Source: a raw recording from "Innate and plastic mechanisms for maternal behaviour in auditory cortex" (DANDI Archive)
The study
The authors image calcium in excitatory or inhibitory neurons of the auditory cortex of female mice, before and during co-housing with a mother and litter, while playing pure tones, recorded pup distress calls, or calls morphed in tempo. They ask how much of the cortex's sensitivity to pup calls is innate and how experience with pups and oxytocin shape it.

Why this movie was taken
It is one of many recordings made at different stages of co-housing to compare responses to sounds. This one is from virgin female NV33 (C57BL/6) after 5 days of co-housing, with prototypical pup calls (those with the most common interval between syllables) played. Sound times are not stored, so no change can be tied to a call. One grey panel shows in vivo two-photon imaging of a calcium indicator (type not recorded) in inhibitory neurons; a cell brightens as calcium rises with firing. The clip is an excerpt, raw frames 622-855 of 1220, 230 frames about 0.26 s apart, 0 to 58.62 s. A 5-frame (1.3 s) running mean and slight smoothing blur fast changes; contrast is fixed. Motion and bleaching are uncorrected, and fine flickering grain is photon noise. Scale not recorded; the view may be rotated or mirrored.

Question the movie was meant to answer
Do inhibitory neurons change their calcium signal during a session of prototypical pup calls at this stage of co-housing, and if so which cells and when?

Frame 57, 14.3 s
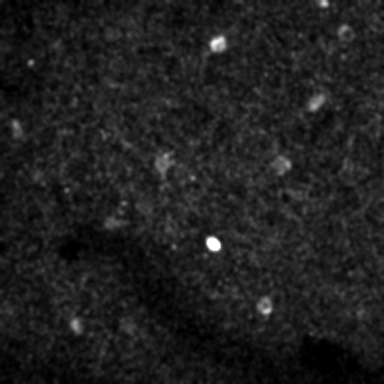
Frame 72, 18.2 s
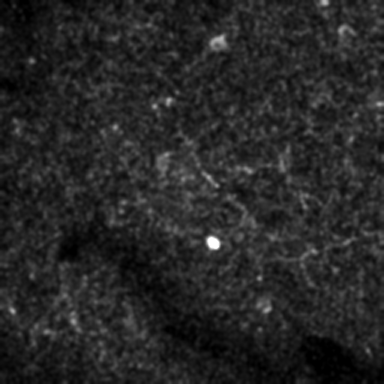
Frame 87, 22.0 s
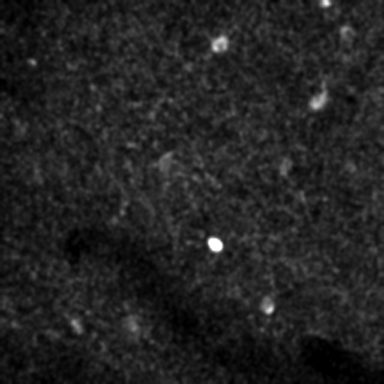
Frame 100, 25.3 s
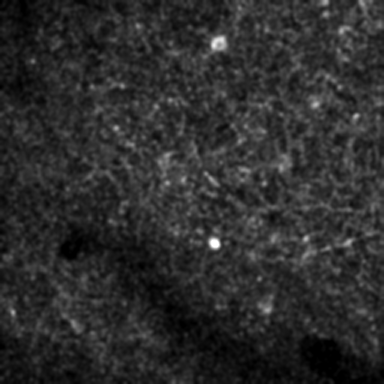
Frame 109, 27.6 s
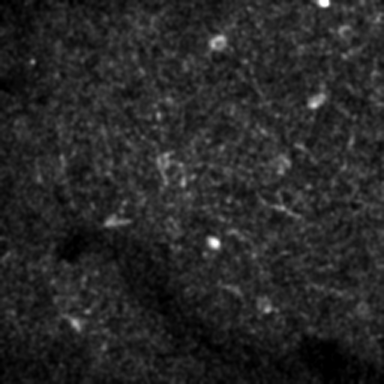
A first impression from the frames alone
Two neurites outlast the mesh on two different returns, which a single up-and-down depth path does not easily explain. Seen in frames: a short oblique segment is clear at 18.2-20.0 s and still visible at 21.8-22.0 s, after most of the mesh has faded. It is back at 25.1-25.3 s and lost by 26.6 s. The branched neurite near the mid-field cell appears at 26.6 s and persists at 27.6-28.4 s, when the mesh is gone and somata are back. So one return keeps the oblique segment without the branch, and the next keeps the branch without the segment. The branch lies almost where branched processes are seen at 5.9 and 56.6 s, so it may not be a 'different' process as note 10 said. Inference: the tissue may move along more than one axis (depth plus tilt or sideways slide), or single dendrites may hold calcium for 1-2 s after the mesh dims. Local dendritic calcium in interneurons is established in other work, but is not shown here.

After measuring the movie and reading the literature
Two nerve-fibre pieces probably mark different movement paths
As a mesh of fine nerve processes faded from view twice, one short fibre lingered the first time and a different branched one the second time, most likely because the tissue passed through the focal plane by different routes, although a signal of the fibres' own cannot be ruled out.

In this clip the field fills five times with a mesh of fine processes and returns to dim tissue with cell bodies. The first reader compared two returns, and the pixels agree. A short oblique process stays bright to frame 86 after one mesh (6.9 SD above random places) while a branched process near the mid-field cell does not rise. After the next, the oblique one is gone by frame 106 and the branch stands out at 106-112. The branch is a standing structure, seen at the same place in other mesh episodes and faintly in quiet frames.

The word 'outlast' needs narrowing. By half-height the oblique process outlasts the mesh by 0.5 s on the first return and leaves 0.7 s before it on the second. It also appears 0.6-0.9 s before the mesh on both entries, whichever of three templates is used. Averaging over five raw frames blurs both signals equally and cannot make this lead. So the process is not merely holding a signal shared with the mesh. It could still fire independently.

What was not tested comes first in weighing causes. No z-stack, second channel or sound times exist, so depth is inferred. The vessel outline, which should not depend on firing, slides about 2.3 px sideways in the first return and not at all in the second. This shows the first return was not pure depth motion. But only 1 of 5 returns shows a slide, and a similar slide at frames 38-45 came with no mesh and no oblique process. The slide is a marker, not a shown cause, and says nothing about the branch.

Also against a pure motion account, the oblique process is absent in 3 of 5 episodes whose mesh peaks look alike (residual r 0.29-0.36), and several somata brighten with the branch. Masked-field similarity weakly links the two oblique periods and not the branch period, but its power is low.

I therefore favour different focal routes, by depth or tilt plus some slide, at about 70%, and keep independent dendritic calcium at about 18%.

Of three other movies opened, one (same mouse and stage) has neurites entering before others, a long one at about frame 13 and a lower group at about 18; its order varies between events. The two others showed no comparable mesh in the frames viewed.

The nearest paper opened, PMC7318612, already describes small structures brightening or dimming with axial shift in awake mouse cortex. Only this instance is new. The source paper could not be read. Biological interest is low; the practical point is that sideways registration alone may not make thin-process signals here readable as activity.

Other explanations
(1) Calcium episode of a single dendrite or cell (oblique, branch or both), about 18%. For: oblique bright only in frames 68-106 and absent in 3 of 5 otherwise similar mesh peaks; several somata brighten at 108-114 with the branch. Against: dips with the mesh at 76-78; falls look abrupt (459 to 74 and 640 to 158 in one undone frame, noise about 150). The lead excludes mere persistence of a signal shared with the mesh, NOT an independent dendritic event.
(2) Strictly one-axis depth motion, about 10%. For: fast passes can skip a thin plane, and the running mean blurs order. Against: vessel slide on return 1; oblique on entry 2 but not exit 2.
(3) Noise, averaging or compression alone, about 2%: z 7-10 against random masks over several independent 5-frame windows.
(4) Sound-evoked neuropil as cause of the mesh: strong peaks at 22, 102, 142, 222 fit a 40-frame spacing but 62 and 182 are empty and 73-85 is off it; sound times not stored, untestable.

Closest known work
Nearest opened: PMC7318612 (passages read), Ryan et al. 2020. Axial shifts of several microns in awake mouse cortex make small structures brighten or dim and mimic activity; dye-filled vessels give depth. Same: thin processes change with displacement, vessel as landmark. Differs: reference volume, second channel, synaptic boutons. Left as new: only this instance, different processes on two returns; no new principle.
PMC6428725 (passages read): dendritic calcium transients in CA1 interneurons of awake mice, traced by z-series at 47 Hz; the kind of evidence the calcium rival needs. Here no tracing and 3.9 Hz.
PMC8387235 (passages read): related pup-call study, photometry; nothing on this.
PMC5559509 (search text only): 2D/3D motion correction, motion artefacts.

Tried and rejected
Noise: rejected. Template circularity of the lead: tested with three templates, lead unchanged. Lateral slide as the cause: not upheld, 1 of 5 returns and one slide without any mesh. Branch as a different process: rejected, but the match also holds in quiet frames so says nothing on timing. Decay fit: not attempted, undone frames carry about 150 units of noise. Masked-field correlation as depth gauge: near zero in most dim frames, weak. Top and lower-left soma centroids: too noisy. 40-frame stimulus grid: not kept. Averaging and excerpting: the 5-frame mean can add up to about 0.5 s to either side of an appearance and so could stretch each neurite's visibility, but it acts equally on neurite and mesh and cannot create a lead, the frame 106-112 branch or its absence at 84-86. The clip is 234 of 1220 raw frames, so the 2 of 5 count may not hold for the session. First registration script failed, rerun.

